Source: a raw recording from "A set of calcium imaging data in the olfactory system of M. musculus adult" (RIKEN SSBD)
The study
In vivo two-photon GCaMP imaging (Olympus FV1000) of the adult mouse olfactory system, from sensory neurons to mitral/tufted cells. The collection compares activity during nasal airflow and during odors at several dilutions.

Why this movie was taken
It is trial 3 at airflow rate 50 (probably mL/min) in field anterior2, one of repeated trials at rates including 50, 200 and 300. It films GCaMP (variant not recorded) in olfactory sensory neuron (OSN) axon terminals in olfactory bulb glomeruli of a living mouse. Both panels show the same 509 x 509 µm field, 1.99 µm per pixel. Left: fluorescence in gray, lightly smoothed. Right: dF/F against the mean of 0-9 s, 4 µm blur: black no change, red +12%, yellow +32%, white +60% or more, blue -10%, cyan -20%. There are 104 frames, 0.429 s apart, as a 3-frame running mean, from 0.0 to 44.2 s. Stimulus times are not recorded; onset near 13 s is only inferred from sampled trials of the series, and the end is unknown. Motion and bleaching are uncorrected, detector offset is not subtracted, and the scan is too slow to resolve sniffs; fast flicker or banding may be aliasing.

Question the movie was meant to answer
Does fluorescence in OSN terminals change during nasal airflow at this rate, and if so where and when?

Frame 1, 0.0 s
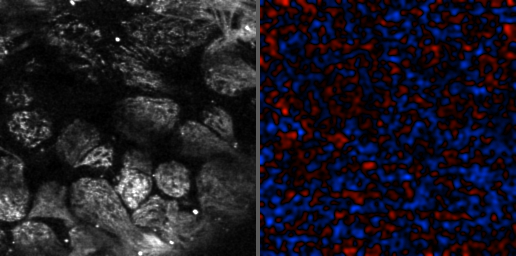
The movie films the surface of a living mouse's olfactory bulb, where axons of olfactory sensory neurons end in glomeruli. The GCaMP-filled axons resolve as rounded, densely textured glomeruli, separated by dark gaps that probably hold unlabelled periglomerular cells and vessels, while streaks and converging bundles nearer one edge look like axons of the nerve layer running in to their targets. From other work, each glomerulus collects axons of neurons expressing the same odorant receptor, so it acts as one input channel. Receptor activation raises cAMP, opens cation and chloride channels and fires the axon; calcium then enters the terminals, drives glutamate release onto mitral/tufted cells and brightens GCaMP. Many of these neurons also respond to mechanical pressure, so airflow without added odor can activate some glomeruli, and the experiment asks which ones and when.

The terminals are now at rest, before the inferred onset. Resting brightness differs between glomeruli, which may reflect indicator level, axon density or depth as much as resting calcium. The dF/F map shows only small rises and falls in a fine mottle that follows no glomerular outline, as expected from detector noise. No glomerulus is coherently active, although sniff-locked calcium changes would be too fast to resolve here.

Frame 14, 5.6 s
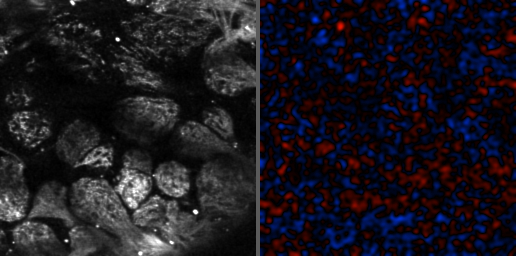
The sensory neuron terminals stay at rest through the first 5.6 s: no glomerulus brightens or dims in a sustained way, and the axon texture inside each one is preserved. The tissue is also holding nearly still, so the same terminals are being compared from frame to frame.

What varies is weak and brief. Several of the densely labelled glomeruli are slightly below baseline around 2.6 s, and by 4.7-5.6 s a faint rise runs as a band across neighbouring glomeruli, with a faint fall just beyond it at 5.6 s. Because the band cuts across glomerular borders, it does not look like one receptor channel switching on. Breathing may drive small calcium cycles in these terminals, which the slow line-by-line scan would catch at different phases and turn into bands, but slight brain movement or noise could do the same. This flicker sets the level that an airflow response must exceed.

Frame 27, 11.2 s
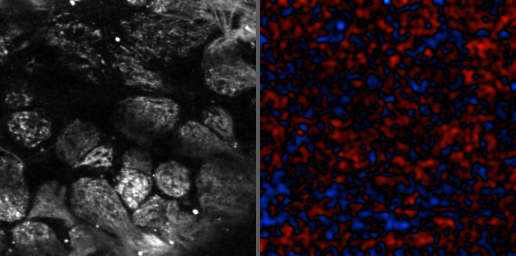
The sensory neuron terminals show a weak, shared brightening that comes and goes, but no glomerulus switches on. Fluorescence stays mottled near baseline to 7.3 s, with a slight rise among the densely packed glomeruli. It then rises modestly across almost the whole field at 8.6-9.4 s and largely subsides by 11.2 s, when a faint fall crosses several of those same glomeruli.

The rise covers glomeruli, axon-rich areas and the dark gaps alike, so it does not look like selective recruitment of receptor channels. A small brain movement or change in focus probably contributes: tiny spots of gain and loss sit side by side in the coarsely speckled glomerulus, and one spot among the scattered axons goes from gain to loss. A deeper breath raising calcium in many terminals at once, with out-of-focus light filling the gaps, is also possible. Because the rise precedes the inferred onset and fades, it is not clear evidence of an airflow response.

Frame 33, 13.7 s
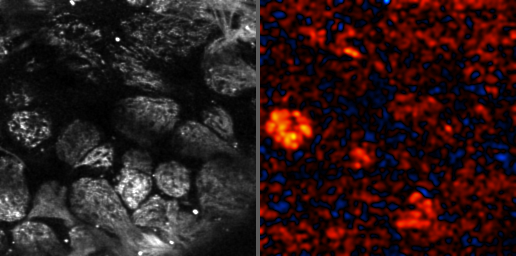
Sensory neuron terminals in a few glomeruli now switch on, the first change in this movie that follows glomerular outlines. Until 13.3 s they show only the earlier flicker. By 13.7 s, the coarsely speckled glomerulus near the edge, at baseline just before, rises by roughly 12-20% across its whole disc. A glomerulus beside the bright cluster rises by about 8%, and a small spot among the scattered axons by about 12%. The small, bright, compact glomerulus reaches only about 6%, and it was already 3-4% up from 11.6 s.

Calcium entry into axon terminals fits best: most densely labelled neighbours and the dark gaps stay near baseline, and the texture holds still, which argues against brain movement. The step matches the inferred onset near 13 s, and the three repeats at this rate switch on the same glomeruli at the same time to within one scan. That makes a link to airflow probable, although the running mean blurs the exact start and size. Airflow is probably exciting receptor channels unequally, through mechanosensitivity or trace odor in the air; this frame cannot separate those.

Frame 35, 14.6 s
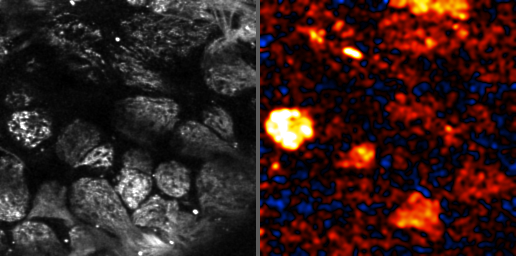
Airflow-sensitive terminals keep loading with calcium, and the response stays selective. The coarsely speckled glomerulus climbs from about 15% to roughly 40-60% over most of its disc, while the small compact glomerulus and the one beside the bright cluster reach only about 10-20%. Channels therefore differ in gain, probably through receptor sensitivity, access to the airflow or resting indicator signal. Because the running mean stretches a step over about 1.3 s, this steady climb may hide a faster calcium rise.

Recruitment also widens. Terminals or axons at the field edge brighten clearly from 14.2 s, perhaps part of a glomerulus lying mostly outside the view. They stand at about 15% when the speckled glomerulus has reached 35%, and the same lag recurs in the three repeats, so their drive probably builds more slowly; scan order could account for part of it. Among the scattered axons, the earlier spot sharpens into a small elongated one near 40%, perhaps a fascicle or the edge of a deeper glomerulus. A large, dim glomerulus across the dense group gains about 5%, as it does in the repeats, so it is probably recruited weakly; the broad central one gains as little, less reliably. Most dense neighbours stay near baseline and the texture holds still, so movement remains an unlikely cause.

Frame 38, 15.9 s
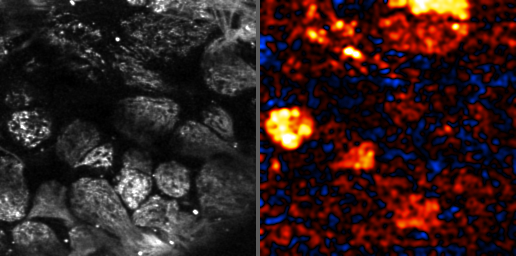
Responding channels now diverge: some terminals pass their calcium peak while others keep loading. The coarsely speckled glomerulus is still near its maximum at 15.0 s, then eases to roughly 25-45% over most of its disc by 15.9 s. The glomerulus beside the bright cluster falls from about 16% to 10%, and the small compact one changes little. The field-edge terminals instead strengthen, reaching about 40-50%. Next to them, a finely textured region keeps a modest rise of about 5-10% that now fills a clearer oval, suggesting a sparsely labelled glomerulus rather than merely passing axons. The same oval rises in the repeats, and strongly in a trial at rate 300, which supports that reading.

Because falling and rising neighbours coexist and the texture holds still, a focus shift or a simple loss of airflow explains this poorly. Probably the fast channels are adapting through calcium feedback on transduction, or interneurons are suppressing calcium entry into their terminals; slower receptor recruitment could keep the edge rising. The faint rise in the broad central glomerulus fades toward flicker level, so its recruitment remains doubtful.

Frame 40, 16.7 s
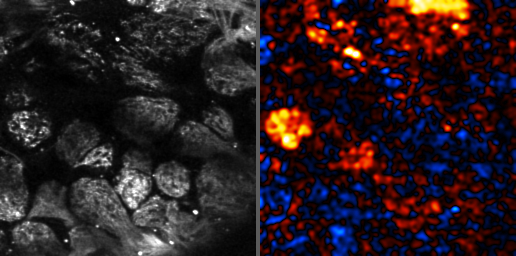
Calcium in the airflow-responsive terminals is now mostly declining, with different channels keeping different amounts. The coarsely speckled glomerulus eases further but still holds roughly 15-30% over its disc, the small compact glomerulus slips to about 10%, and the one beside the bright cluster breaks into weak patches near 4%, close to flicker level. The field-edge terminals stop rising and ease to about 33-43%, while the elongated spot among the scattered axons barely changes. The neighbouring oval also fades and fragments to about 5%.

Part of the decline is shared: from 16.3 s many densely labelled, unresponsive glomeruli fall by 1-3%. A breathing-phase change, slight focus drift or increased blood absorption could cause this, but it is too small to account for most of the loss in any responder, so adaptation or presynaptic inhibition probably continues. One small, densely labelled glomerulus drops faster than its neighbours, from baseline at 15.9 s to about 5% below it. It does the same in the repeats, so airflow may be lowering calcium in this channel while raising it in others. This interval does not show that airflow has ended.

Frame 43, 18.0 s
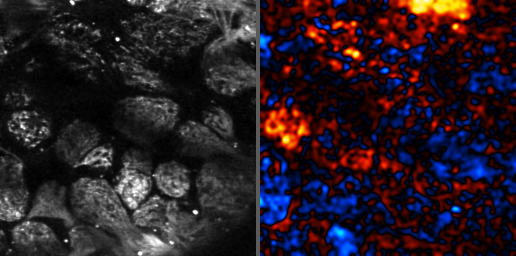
Calcium keeps falling in the airflow-responsive terminals, but at channel-specific rates. The coarsely speckled glomerulus drops to roughly 8-18% over most of its disc, mainly by 17.6 s, with its strongest spot near 30%. The elongated spot among the scattered axons falls from about 33% to 18%, and the small compact glomerulus to about 6%, whereas the field-edge terminals stay near 33%, without further decline after 17.2 s. Continuing airflow with partial adaptation would fit, as would slow calcium clearance after airflow ends.

Two glomeruli now fall below baseline within their own outlines: the small, densely labelled one by about 10%, and the large one on the same edge as the speckled glomerulus by about 8%. The rounded glomerulus beneath the converging axon bundles dips by only a few percent, mostly in its lower half. In other work, glomeruli carry basal calcium that falls when nasal airflow is blocked (PMC13116878), so there is a resting level to lose. Inhibition of the sensory neurons themselves, or loss of breathing-driven input, could do this; lateral presynaptic inhibition is less likely, because that control is reported to act largely within a glomerulus (PMC7335155). Thin rims of gain beside dimming glomeruli fit a displacement of less than half a micrometre, too little to dim whole glomeruli, although a change in depth cannot be excluded.

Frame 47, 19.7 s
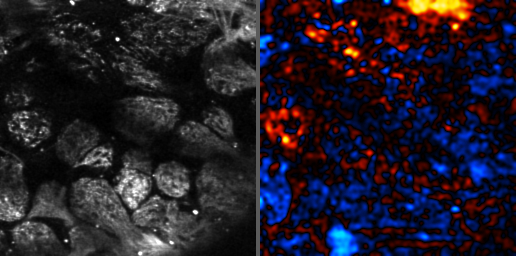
Most airflow-responsive terminals continue losing calcium, while the field-edge terminals hold theirs. The coarsely speckled glomerulus falls gradually until part of its interior reaches baseline, leaving a patchy rim at about 5-10% and one spot near 20%; its axons may clear calcium unequally, or noise and slight movement may exaggerate the hollow. The small compact glomerulus, steady near 6% at 18.5 s, reaches baseline by 19.7 s. The field-edge terminals stay near 33%, and the elongated spot among the scattered axons persists at 16-19%. This spread argues against one shared decay, although slower clearance in some terminals could still leave it after airflow ends.

The below-baseline state also consolidates. The small, densely labelled glomerulus reaches about 15% below baseline, and the large one on the same edge as the speckled glomerulus stays at 5-9% below, across nearly its whole outline. Both dips recur at the same time and size in the three repeats, which fits an airflow-linked fall in resting calcium better than bleaching or chance drift. A reproducible change in blood absorption or tissue depth could also do it. The shallower dip of 1-3% across neighbours and gaps need not share that cause.

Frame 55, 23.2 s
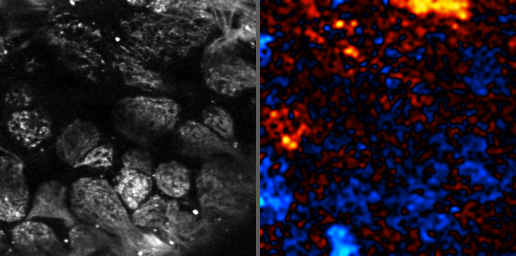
Calcium in the strongest airflow-responsive terminals has settled onto a fluctuating plateau. The field-edge terminals dip from about 33% to 25% near 21.4 s and recover to 30% by 23.2 s, and the coarsely speckled glomerulus stops declining: its patchy rise of about 5% and one spot near 20% persist. The elongated spot among the scattered axons climbs again to about 22% at 21.5-21.9 s, then falls to 15%. Slow calcium clearance cannot produce these renewed rises, and in a trial at rate 300 the speckled terminals lose a load of 50% within about 2 s. Continuing calcium entry is more likely, probably from partly adapted sensory neurons still driven by airflow, although a small focus offset could sustain the weak residue in the speckled glomerulus.

The small compact glomerulus rises by only about 2% at 21.0-21.9 s and loses this by 23.2 s, too little to call renewed recruitment. The two dimmed glomeruli stay about 15% and 8% below baseline, whereas the shallower dip across neighbours and gaps lifts briefly near 22.3 s and returns. That reversal fits breathing or slight movement better than bleaching; a sustained loss of calcium remains likely in the two steadier dips.

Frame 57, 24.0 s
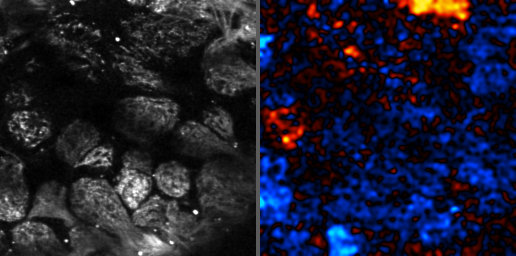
The responsive terminals hold most of their calcium plateau while a weak, shared dip returns around them. The field-edge terminals stay at roughly 25-31%, and the coarsely speckled glomerulus keeps its patchy rise of about 5%, though its strongest spot weakens slightly. The elongated spot among the scattered axons also persists, near 13%, but the faint rise around it mostly fades by 24.0 s. Sustained entry of calcium into these few channels remains the likeliest reading.

The dip spreads from the densely labelled glomeruli at 23.6 s to the broad central glomerulus and many gaps by 24.0 s. The rounded glomerulus beneath the axon bundles now lies about 4% below baseline over most of its outline, no deeper than several of its neighbours, and the adjoining axon-rich region dims too. Presynaptic inhibition acts at terminals, so this spread beyond glomeruli points more to breathing phase, slight focus change or blood absorption. The small, densely labelled glomerulus is the exception, still near 14% below baseline. The texture shows no obvious sideways shift, but a small change in depth could escape notice.

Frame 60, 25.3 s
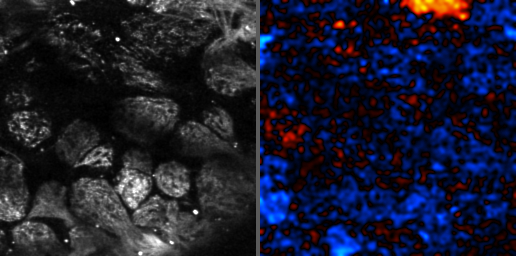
The calcium plateau now gives way in all the airflow-responsive terminals. The elongated spot among the scattered axons falls from about 13% to 4%, small fragments near flicker level, and the coarsely speckled glomerulus keeps its patchy rise to 24.5 s, then fades to about 2% by 25.3 s. The field-edge terminals decline more slowly, from about 27% to 22%. Calcium entry is weakening everywhere at once, which fits falling drive better than separate adaptation. In trials at rates 200 and 300 the speckled glomerulus collapses from about 23.6-24 s, so airflow probably ends near that time in this series.

The most strongly dimmed, densely labelled glomerulus moves the opposite way, recovering from about 14% to 9% below baseline. Excited channels falling while a suppressed one recovers is what the end of a common stimulus would produce, and neither bleaching nor one shared focus change explains it. The shallow dip reaches more of the axon-rich area and may take a few percent from the weak residues, and the rounded glomerulus beneath the axon bundles sits 3-5% below baseline within it.

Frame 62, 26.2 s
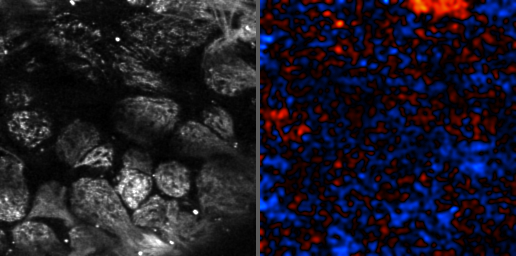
The field-edge terminals, the last channel with a strong calcium load, now lose it quickly. They fall from about 22% at 25.3 s to 18% at 25.7 s and 14% by 26.2 s. The shared dip lifts across much of the field over the same interval, so the general background shift cannot explain this fall. Calcium entry there is probably stopping because airflow has ended, with clearance and slowly fading receptor drive setting the pace; the repeats at this rate lose the same plateau at about this time, which makes a chance focus change unlikely. The coarsely speckled glomerulus has little left to lose: its weak residue stays near 2% and only shifts among patches.

The large glomerulus on the speckled one's edge also climbs back, from about 9% to 3% below baseline, with its dip now broken into patches. It recovers partly alongside neighbours and gaps, so breathing, blood absorption or slight focus change may contribute. The small, densely labelled glomerulus recovers from about 9% to 6% below baseline, as expected if airflow had been holding its resting calcium down.

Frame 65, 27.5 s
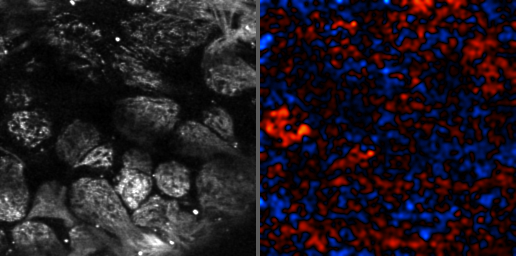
The field-edge terminals lose almost all their remaining calcium, from about 14% to 6%, while weak rises begin elsewhere. The small compact glomerulus gains about 4% along its own outline by 27.5 s. The rounded glomerulus beneath the converging axon bundles moves from slightly below baseline to about 3% above it. The coarsely speckled glomerulus climbs from about 2% to 6% by 27.5 s, strongest in a few patches of 10-17%.

These gains are barely larger than a shared lift of about 2% that arrives with them, seen in unresponsive neighbours and as a faint band across glomeruli and gaps at the densely labelled edge. A slight return of focus or a change in breathing could produce most of the speckled glomerulus's rise. Renewed calcium entry is possible in the compact and rounded glomeruli, whose outlines are starting to show, perhaps as a change in airflow re-excites partly recovered neurons. The small, densely labelled glomerulus returns almost to baseline, so its dip has reversed within about three seconds of the responders' decline.

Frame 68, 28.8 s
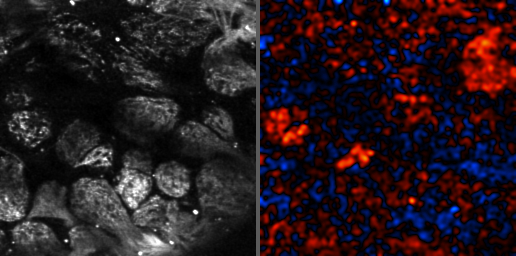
The rounded glomerulus beneath the converging axon bundles now begins a response of its own, as a channel that showed no clear response in the first wave. Its faint, patchy rise of about 3% at 27.5 s fills most of its outline by 28.8 s, at roughly 6-10%. The small compact glomerulus climbs in parallel to about 10%, with spots near 18%, while the coarsely speckled one stays near 7% and the field-edge terminals fade to about 5%. The sharpening outlines favour calcium entry into these two channels over the shared lift, which adds only about 1%.

The active channels are therefore changing, which a single decaying response cannot explain. All three repeats at this rate show the rounded glomerulus rising late, so a chance deep breath is unlikely. The fast channels have just lost their drive, so the end of airflow, or the return to unassisted breathing after it, is the likeliest trigger; release from inhibition or slow odor arrival are other possibilities. Most neighbours stay near baseline with stable texture, so a global focus shift is less likely. The broad central glomerulus gains only along one strip, too little to call recruited.

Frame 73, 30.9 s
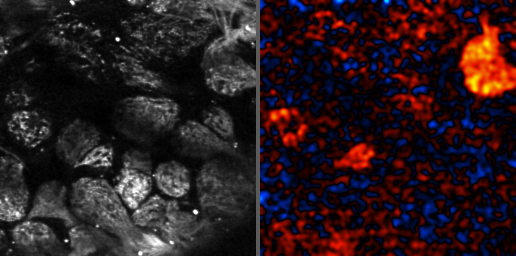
Sensory neurons feeding the rounded glomerulus now drive it into the strongest response of the second wave. Its terminals climb steadily from about 8% to roughly 15-23% across the disc, nearing 30% in the strongest spots at the lower rim and toward the axon entry. From 30.5 s the rise also extends clearly into a converging axon bundle above it, at about 12%, which suggests that calcium is entering the incoming axons as they fire. The sharp border, near-baseline surroundings and stable texture make local tilt less likely.

This channel loads more slowly than the early responders and was quiet in the first wave. Probably its neurons are being recruited over successive breaths after airflow has ended, or by a trace odor; the missing stimulus record prevents a firm choice. The small compact glomerulus holds about 10%, while the coarsely speckled one hollows to a patchy rim near 5%, so the second wave is not one shared surge. The once-dimmed, densely labelled glomerulus overshoots to about 8% above baseline near 30.5 s, but its neighbours along that edge rise by 3-4% too. The broad central glomerulus still gains only in faint patches.

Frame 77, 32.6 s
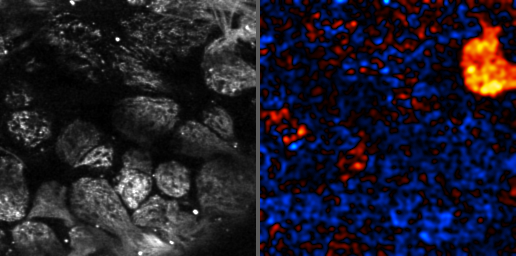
The rounded glomerulus keeps loading with calcium while the other second-wave channels lose theirs. Its terminals gain only slightly, from about 19% to 22%, with the strongest spots near 40% at the lower rim. Over the same interval unresponsive neighbours lose 3-4%, so its calcium is probably rising faster than the raw signal suggests. The rise still reaches about 10% in the converging axon bundle, which fits continued firing of its sensory neurons. Meanwhile the small compact glomerulus slips from about 10% to 3%, mainly by 32.6 s, and the coarsely speckled one breaks into fragments.

The shared dip returns first as a band across glomeruli and gaps at 31.3-31.8 s, then over most of the densely labelled area by 32.6 s. Breathing-linked calcium, blood absorption or slight focus change sampled by the slow scan could produce this. It probably accounts for about half of the weak responders' decline. The rounded glomerulus rises against it, strengthening the case for selective, sustained input to that channel.

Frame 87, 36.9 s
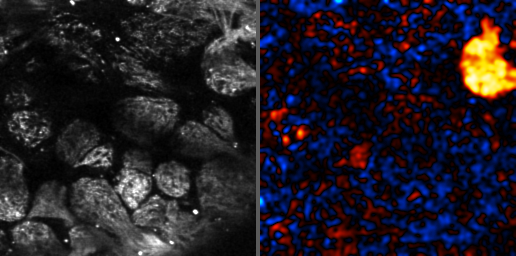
Sensory neurons feeding the rounded glomerulus keep raising the calcium in its terminals. From about 25% at 33.9 s the load climbs to roughly 30-42% over most of the disc by 36.9 s, and its upper part nearly catches up with the lower rim. The climb begins while the shared dip is still deep, so background recovery cannot explain it all. The bundle toward the axon entry rises with it, from about 10% to 16%, consistent with continued firing.

A rise lasting over nine seconds without visible adaptation differs from the early channels' peak and decline. These neurons probably receive slowly building drive, such as a trace odor accumulating in nasal mucus, summation over breaths, or recovery from the preceding airflow; reduced presynaptic inhibition could add to it. In single trials at rates 200 and 300 this glomerulus shows no such load, so the response appears to depend on airflow rate rather than on time alone.

The small compact glomerulus holds about 5% and the coarsely speckled one keeps only fragments. The shared dip, strongest at 33.0-33.9 s, then largely lifts, again favouring a reversible cause over bleaching.

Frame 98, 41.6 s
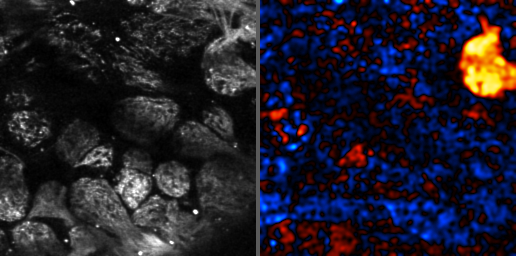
The rounded glomerulus stops loading and starts to release its calcium. Its terminals hold a median of about 35% from 36.9 s to 40.3 s, with the lower rim at 40-48%. By 41.6 s the middle and the side toward the field edge are near 25%, and the lower rim has dropped to 36-38%, while the upper part near the axon entry still holds about 37%. The elevated bundle above falls with it, from about 18% to 13%, as expected if its sensory neurons fire less. Drive is probably waning, through late adaptation or clearance of a trace odor, but a returning shared dip of about 3% could account for up to half of the drop.

The small compact glomerulus keeps about 5%, and the coarsely speckled one only rim fragments. The small, densely labelled glomerulus that had been dimmed now sits faintly above baseline, near 5%, throughout; a rebound after its earlier dip is possible, since two of the repeats show a somewhat larger one. By 41.6 s a straight-edged dip crosses its neighbours and gaps, fitting breathing or movement sampled line by line rather than inhibition of particular channels.

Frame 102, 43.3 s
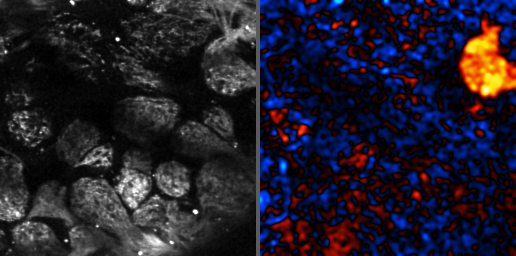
Calcium in the rounded glomerulus keeps falling slowly, so its sensory neurons are probably driving it less. Much of its disc eases from about 23-39% at 41.6 s to roughly 20-29% by 43.3 s, while the strongest spots stay near 38%. The upper part near the axon entry, which had held best, now drops from about 37% to 28%. Over the same interval the shared dip lifts from several densely labelled glomeruli, so a general optical change cannot explain the continuing fall. The converging axon bundle fluctuates and ends near 12%, clearly below its earlier level but still raised. A slow decline with the axons still elevated fits waning input better than an abrupt stop, perhaps as a trace odor clears or adaptation builds, though the missing stimulus record leaves this open.

The small compact glomerulus slips to about 4%, and the coarsely speckled one keeps only rim fragments. The band of dimming disappears across glomeruli and gaps together, again favouring breathing, movement or blood absorption over channel-specific inhibition.

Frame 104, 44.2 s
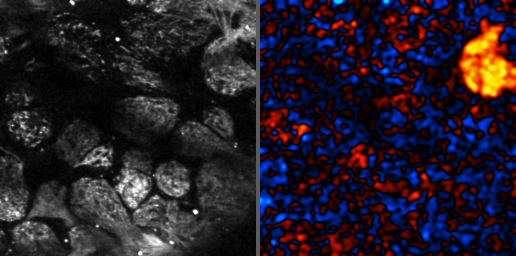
The rounded glomerulus ends the movie with its terminals still loaded, so its sensory neurons are probably still firing. Its slow fall pauses: most of the disc stays near 20-31%, and the axon bundle remains elevated at about 13%. The small compact glomerulus keeps patches near 5%, and the coarsely speckled one only rim fragments. The faint rise in the once-dimmed glomerulus at the densely labelled edge breaks up to about 3%. Elsewhere the mottle coarsens without following glomeruli, as expected from noise.

Fluorescence therefore does change, but in few channels: a fast, adapting group from about 13.7 s, a small group that dims from about 16.3 s, and a slow riser from about 27.5 s. The first two track the inferred airflow period, through mechanosensitivity, trace odor or inhibition; the third follows its probable end near 24 s. All three recur in the three repeats at this rate, so the pattern is reproducible and tied to the trial, although without recorded stimulus times its link to airflow stays inferred.

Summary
Each glomerulus pools axon terminals of sensory neurons that, from other work, share one odorant receptor. When these neurons fire, calcium enters the terminals, releases glutamate and brightens GCaMP. Until 13.3 s the movie shows only weak flicker that ignores glomerular borders. By 13.7 s a few channels switch on: the coarsely speckled glomerulus averages about 50% near 15 s, the small compact one and the one beside the bright cluster reach about 16-18%, an elongated spot among scattered axons about 40%, and field-edge terminals peak near 44% at 16 s. The speckled glomerulus then falls to a residue of about 5% by 20 s, while the edge terminals hold 25-33% until about 24 s and lose it by 27 s, probably reflecting different adaptation and then the end of airflow. A small, densely labelled glomerulus does the opposite, dipping about 15% below baseline from 16.3 s and recovering from about 25 s. From 27.5 s the small compact glomerulus regains about 10%, and the previously quiet rounded glomerulus loads slowly to a median of 35% by 36.9 s, ending near 26%. Most other glomeruli stay within a few percent of baseline, with shared, reversible dips that could be breathing, blood absorption or focus change.

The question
The movie answers largely yes. Fluorescence clearly changes, and the changes follow a few glomerular outlines. The 13.7-15.9 s frames show the fast group, 24.0 s shows what persists, and 30.9-44.2 s show the late rounded glomerulus. Lateral movement stays below about half a micrometre and most neighbours do not respond, so movement is an unlikely cause. Three further trials at this rate repeat the fast group, the dip and the late rise at nearly the same times. In single trials at rates 200 and 300 the speckled glomerulus collapses from about 23.6-24 s, which suggests airflow lasts from about 13 to 24 s; at 300 the fast group responds more strongly and barely adapts until then. The link to airflow remains inferred because stimulus times are missing, mechanical drive cannot be separated from trace odor, and one trial at each higher rate gives only a first look at rate dependence.

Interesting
1. The rounded glomerulus is silent during the probable airflow and loads only afterwards (28.8-36.9 s). It does so in all four trials at rate 50 but not in the single trials at 200 and 300, so weak airflow may leave a slow after-response that stronger flow prevents. The late rise is convincing; its cause is open. Record airflow and respiration, randomize rates, and vary flow duration to see whether the rise follows the end of the stimulus.

2. Calcium also rises by 10-18% in the bundle entering this glomerulus (30.9, 44.2 s), and falls with it, while tissue as far away on the glomerulus's other sides stays flat. This suggests ongoing axonal firing rather than purely local modulation of terminals. Moderately sure; scattered glomerular light could contribute. Image the bundle faster at several depths, and silence the epithelium.

3. One small, densely labelled glomerulus dims by about 15% during the probable airflow (19.7, 24.0 s) and recovers afterwards, in every trial examined. Its sensory neurons may lose resting activity while others are excited; inhibitory responses of sensory neuron glomeruli are known for odors (PMC7335155). The dip is reliable, but a repeatable change in blood absorption or depth could mimic it. Add a calcium-independent reference dye, and test whether plugging the nostril or blocking GABA-B receptors abolishes it.

